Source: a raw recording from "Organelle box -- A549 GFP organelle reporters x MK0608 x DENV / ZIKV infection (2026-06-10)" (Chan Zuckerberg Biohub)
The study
Live human lung adenocarcinoma A549 cells carry one GFP organelle marker and one mCherry virus reporter. They are uninfected or infected with the matching virus (dengue or Zika), with MK-0608, which blocks viral genome replication, or DMSO.

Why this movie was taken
It is one field of many in a systematic collection, not chosen for what it shows. These cells received dengue virus and DMSO, without antiviral; other wells with this marker are uninfected or have MK-0608 at 30 uM. Top left: GFP-G3BP1, a stress granule marker. Top right: label-free phase, one plane. Bottom left: mCherry pAL40, a dengue infection sensor; from general knowledge, such sensors are anchored in the endoplasmic reticulum and move to the nucleus once the viral protease cuts them. Bottom right: merge, GFP green, mCherry magenta. Spinning-disk confocal, 0.352 µm per pixel. Only four frames, at 0, 6, 12 and 18 h after the first; filming began a few hours after virus addition, dose not given. GFP is a maximum projection that may miss part of the cells' depth. Gamma is 0.7, contrast is fixed and bright parts can saturate; bleaching, drift and focus are uncorrected. Cells can move, divide or detach unseen between frames.

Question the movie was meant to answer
How do the distributions of G3BP1 and the sensor, and the cells themselves, compare across these time points after dengue virus is added without antiviral?

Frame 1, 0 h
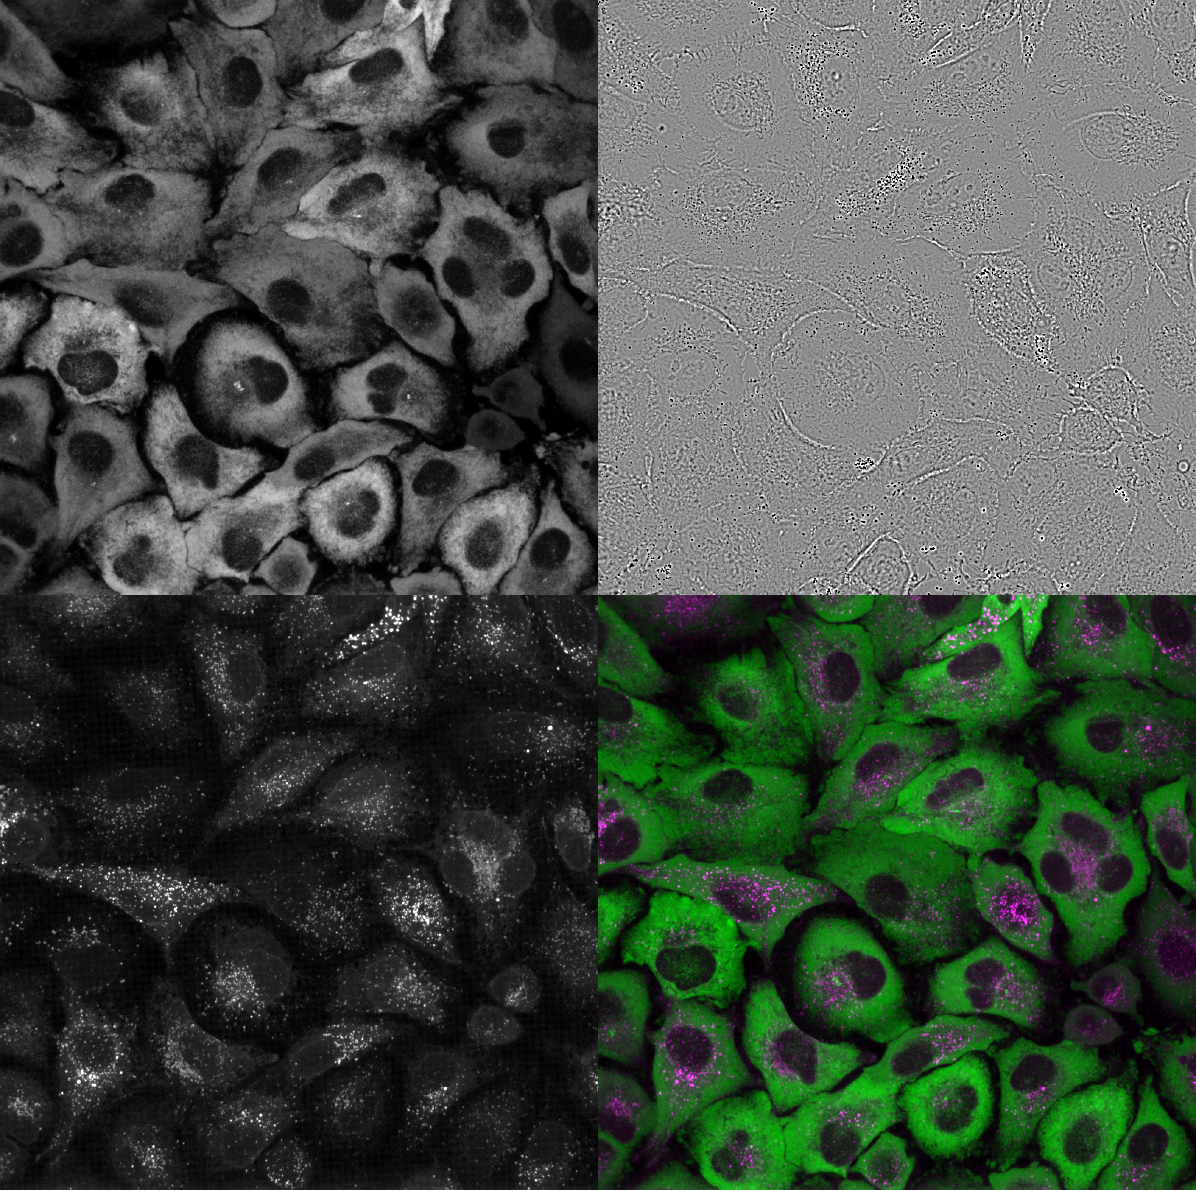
These A549 cells form a nearly confluent epithelial sheet in which two reporters follow different sides of a dengue infection. G3BP1 is an RNA-binding protein that normally stays dispersed in the cytoplasm. When stress stalls translation, for instance after double-stranded RNA activates PKR, freed mRNA lets it condense into stress granules, though in other work flaviviruses often suppress this. Dengue translates and replicates on ER membranes, where its NS2B-NS3 protease should cut the sensor and free mCherry to enter the nucleus. With no antiviral, replication is free to proceed.

For now, the cells show little sign of either response. G3BP1 fills the cytoplasm and is largely excluded from nuclei, at levels that differ between cells, and no cell has widespread granules. A few cells carry one or two bright dots beside the nucleus; their pairing and position suggest centrosomes more than stress granules, but no centrosome marker confirms this. The sensor gives a faint cytoplasmic signal, a nuclear rim in some cells, and many perinuclear puncta, perhaps lysosomes holding acid-resistant mCherry. No nucleus is clearly filled, so protease activity is not yet detectable, which fits an early infection but cannot show which cells the virus has entered. Most cells are flat and spread; one has three nuclei.

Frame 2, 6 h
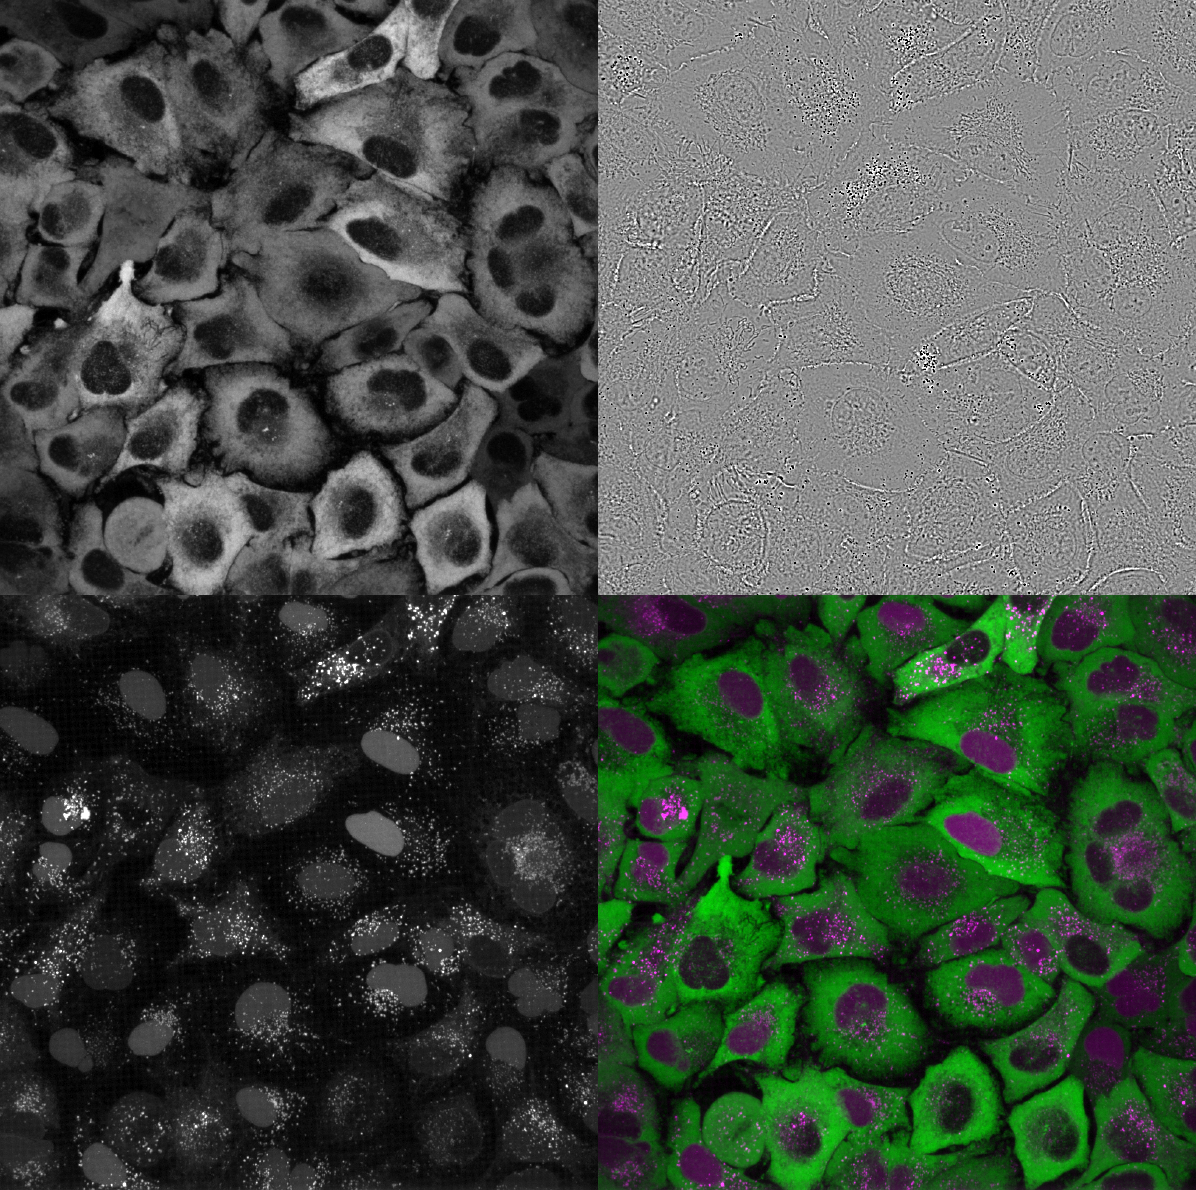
Dengue protease now appears active in much of the sheet: mCherry fills many nuclei that were dark at 0 h, as expected once NS2B-NS3 cuts the sensor from the ER. The viral polyprotein has therefore probably been translated in these cells, most likely amplified by replication, though only the MK-0608 wells could show how much replication contributes. Nuclear signal ranges from strong to barely detectable between neighbours, including the trinucleate cell, whose nuclei remain dim. Staggered entry, different replication rates or unequal sensor expression could explain this.

G3BP1 stays dispersed in the cytoplasm even where nuclei are filled with mCherry, so protease activity is not accompanied by widespread stress granules. Dengue may be suppressing them or hiding its double-stranded RNA within ER membranes. The paired dots persist beside one large cell's nucleus, favouring centrosomes. The sheet remains spread and still proliferates: one rounded cell excludes G3BP1 from a central bar, probably a metaphase plate, and its sensor location cannot be read without a nuclear envelope.

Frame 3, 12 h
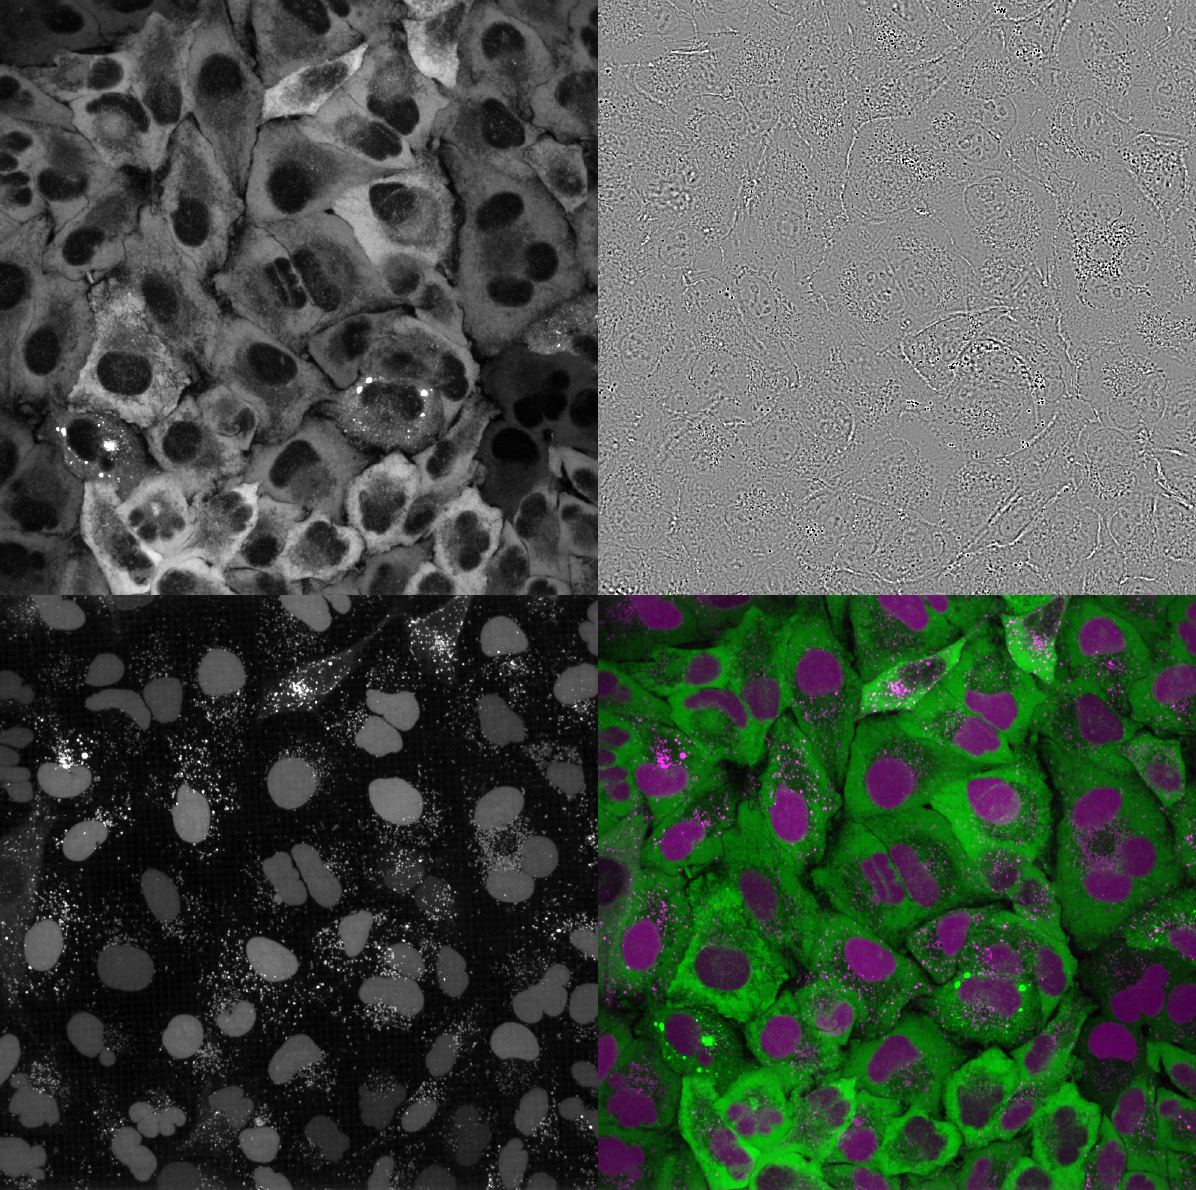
Dengue protease activity has now spread through nearly the whole sheet: mCherry fills most nuclei, including all three of the trinucleate cell, so its dimness at 6 h more likely reflected delayed cleavage than too little sensor. A few cells, including two narrow, G3BP1-rich ones, still hold the sensor mainly in cytoplasm and puncta, with poorly filled nuclei; they may be uninfected or lagging.

Two cells have condensed G3BP1 into bright foci of varied size around the nucleus, one of them also with a compact juxtanuclear cluster and a depleted dispersed pool. A third cell, at the edge of the field, carries finer, fainter foci. These are probably stress granules, perhaps after PKR senses viral double-stranded RNA. All three have mCherry-filled nuclei, yet most equally positive neighbours keep G3BP1 dispersed, so granules are an exception within infection, or too brief to catch at 6 h intervals.

More nuclei in this field are indented or lobed than before, some curving around a rounded juxtanuclear zone. Remodelled ER could press on them, but uninfected A549 cells in a sister well carry similarly lobed nuclei, so crowding or abnormal division may suffice. The sheet remains attached, without obvious widespread death.

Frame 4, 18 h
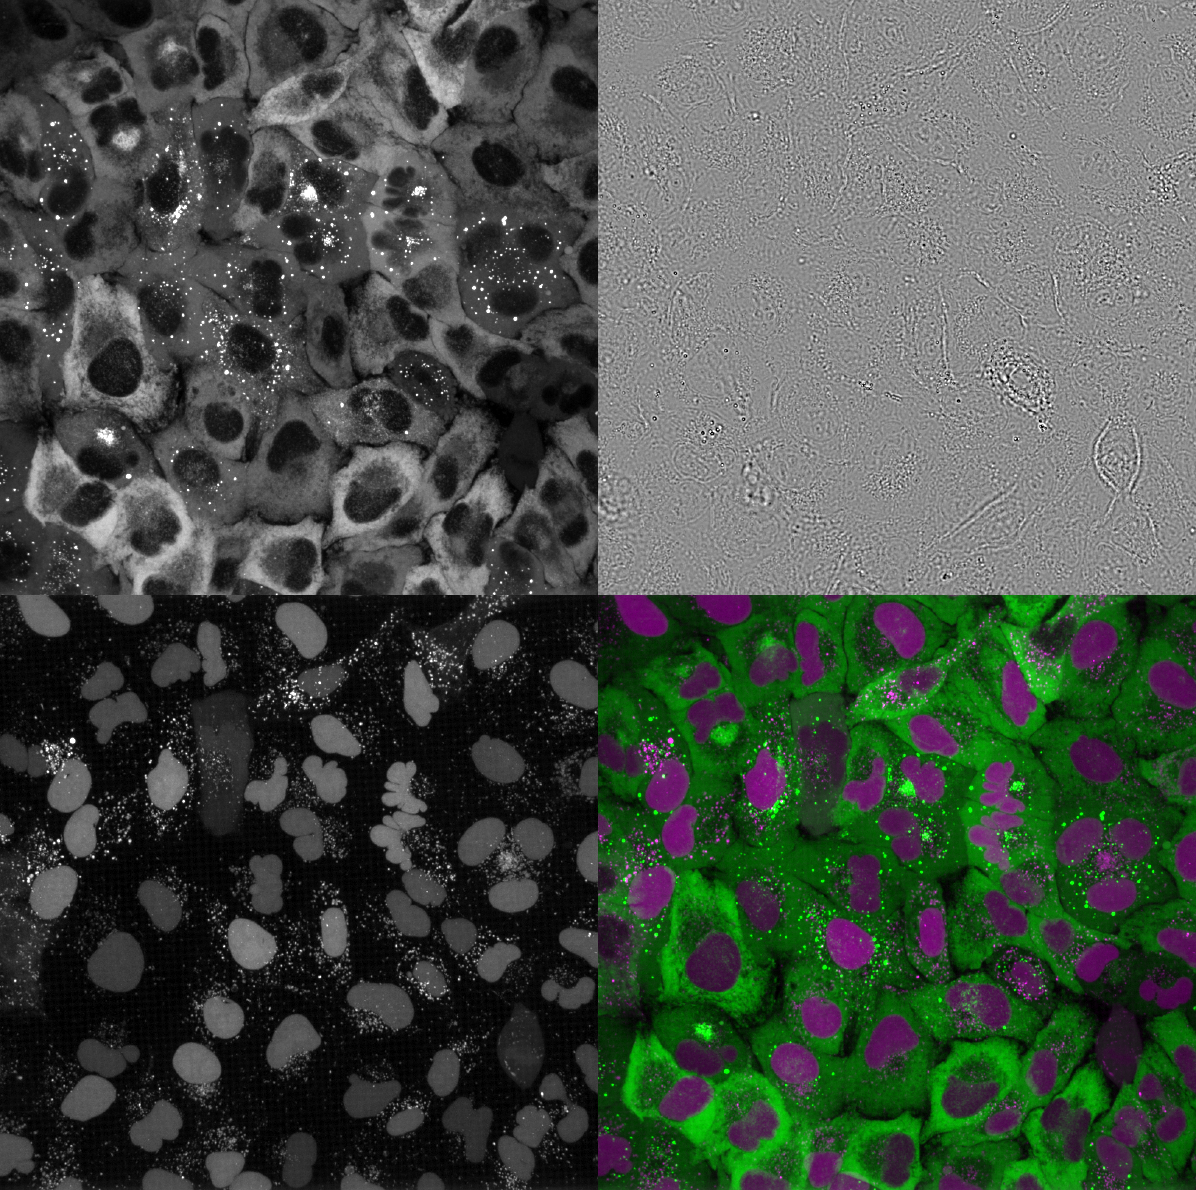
G3BP1 condensation, rare at 12 h, now occurs in many cells with mCherry-filled nuclei, including the trinucleate cell, so granules look more like a late phase of infection than an exception. Many cells scatter round foci, mostly 1 to 2 µm across, through the cytoplasm. Several of these same cells also pack G3BP1 into a tight juxtanuclear cluster, some visibly made of small foci, so clusters may be granules gathered there. A few cells instead hold only a smooth patch cupped by an indented nucleus, perhaps G3BP1 near viral RNA or replication membranes. The scattered foci are probably stress granules, as viral RNA sensing or translation stress overcomes dengue's suppression. One granule-bearing cell from 12 h, recognisable by its small extra nucleus, keeps its cluster but has lost most scattered foci; the other apparently shows weaker foci. Several G3BP1-rich, mCherry-positive cells remain granule-free, so neither protease activity nor abundant G3BP1 is enough.

One lagging narrow cell now has a filled nucleus; its neighbour and a cell at the field's edge still lag. In two cells mCherry fills the whole cell: one has contracted around a G3BP1-free bar, probably a metaphase plate; the other carries foci and still excludes G3BP1 from a lobed nucleus, perhaps after nuclear leakage or recent division. One cell with foci looks shrunken and granular, but most stay attached.

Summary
Dengue translates its polyprotein on ER membranes, where NS2B-NS3 should cut the sensor and let mCherry enter the nucleus. G3BP1 reports a host response: it stays dispersed until stalled translation frees mRNA on which it can condense.

At 0 h no nucleus was clearly filled with mCherry, and G3BP1 was dispersed apart from probable centrosomal dots. By 6 h mCherry filled at least a third of nuclei, unevenly, still without widespread granules. By 12 h at least three quarters of nuclei were filled; two cells clearly carried G3BP1 foci and a third carried faint ones. By 18 h more than ten cells did, as scattered foci, juxtanuclear clusters or both. At the level of the sheet, granules thus trailed protease activity by hours, perhaps because dengue first suppresses or hides from RNA sensing and later loses that control. Dengue suppressed stress granules in Huh7 cells (PMC5225315), whereas West Nile virus induced G3BP1 granules in about 30% of infected A549 cells by 24 h (PMC13288479), so cell type and virus may matter. The sheet stayed attached and crowded, with a few lagging cells and one shrunken, granular cell that carried foci.

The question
The movie answers this partly. It shows the order clearly: sensor outside filled nuclei at 0 h, in many nuclei at 6 h, in most at 12 and 18 h; G3BP1 dispersed at 0 and 6 h, condensed in two or three cells at 12 h and in many at 18 h. Lobed nuclei become more noticeable from 12 h, without widespread loss of cells.

Alone it cannot show that infection caused these changes. Two uninfected fields support the link for sensor and granules: almost no nuclei filled and no wave of foci through 18 h. They do not for lobing, which was as common there. In one dengue field with MK-0608, filling was delayed but reached over half the nuclei by 18 h, so replication probably speeds the signal; foci filled one giant cell at 12 h and were gone at 18 h, so foci can be transient. Two other untreated dengue fields of this well also gained filled nuclei and later foci, but they are not independent replicates. Six-hour gaps hide brief granules and blur cell identities, and G3BP1 foci alone do not prove stress granules.

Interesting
1. G3BP1 takes several forms at 18 h: scattered foci, tight clusters often in the same cells, and smooth juxtanuclear patches in a few cells without foci. The forms are clear, their identities uncertain: stress granules, granules gathered by transport, or G3BP1 at viral RNA or replication membranes. Staining for TIA1, eIF4G, poly(A) RNA, double-stranded RNA and NS3, plus cycloheximide, which dissolves typical stress granules, would separate them.

2. Several G3BP1-rich cells with filled nuclei stay granule-free, while many granule-bearing cells have a dim dispersed pool. Condensation may depend on infection stage or PKR signalling more than G3BP1 abundance, or may deplete the pool. I am moderately sure of the pattern. Frequent imaging, per-cell tracking and PKR knockout would test it.

3. Nuclei are lobed around a juxtanuclear zone, but uninfected cells show this too, so faulty division or crowding may explain much of it. Whether remodelled ER adds to it is unknown. ER, lamin and centrosome markers, with mitoses followed every few minutes in infected and uninfected wells, would tell.

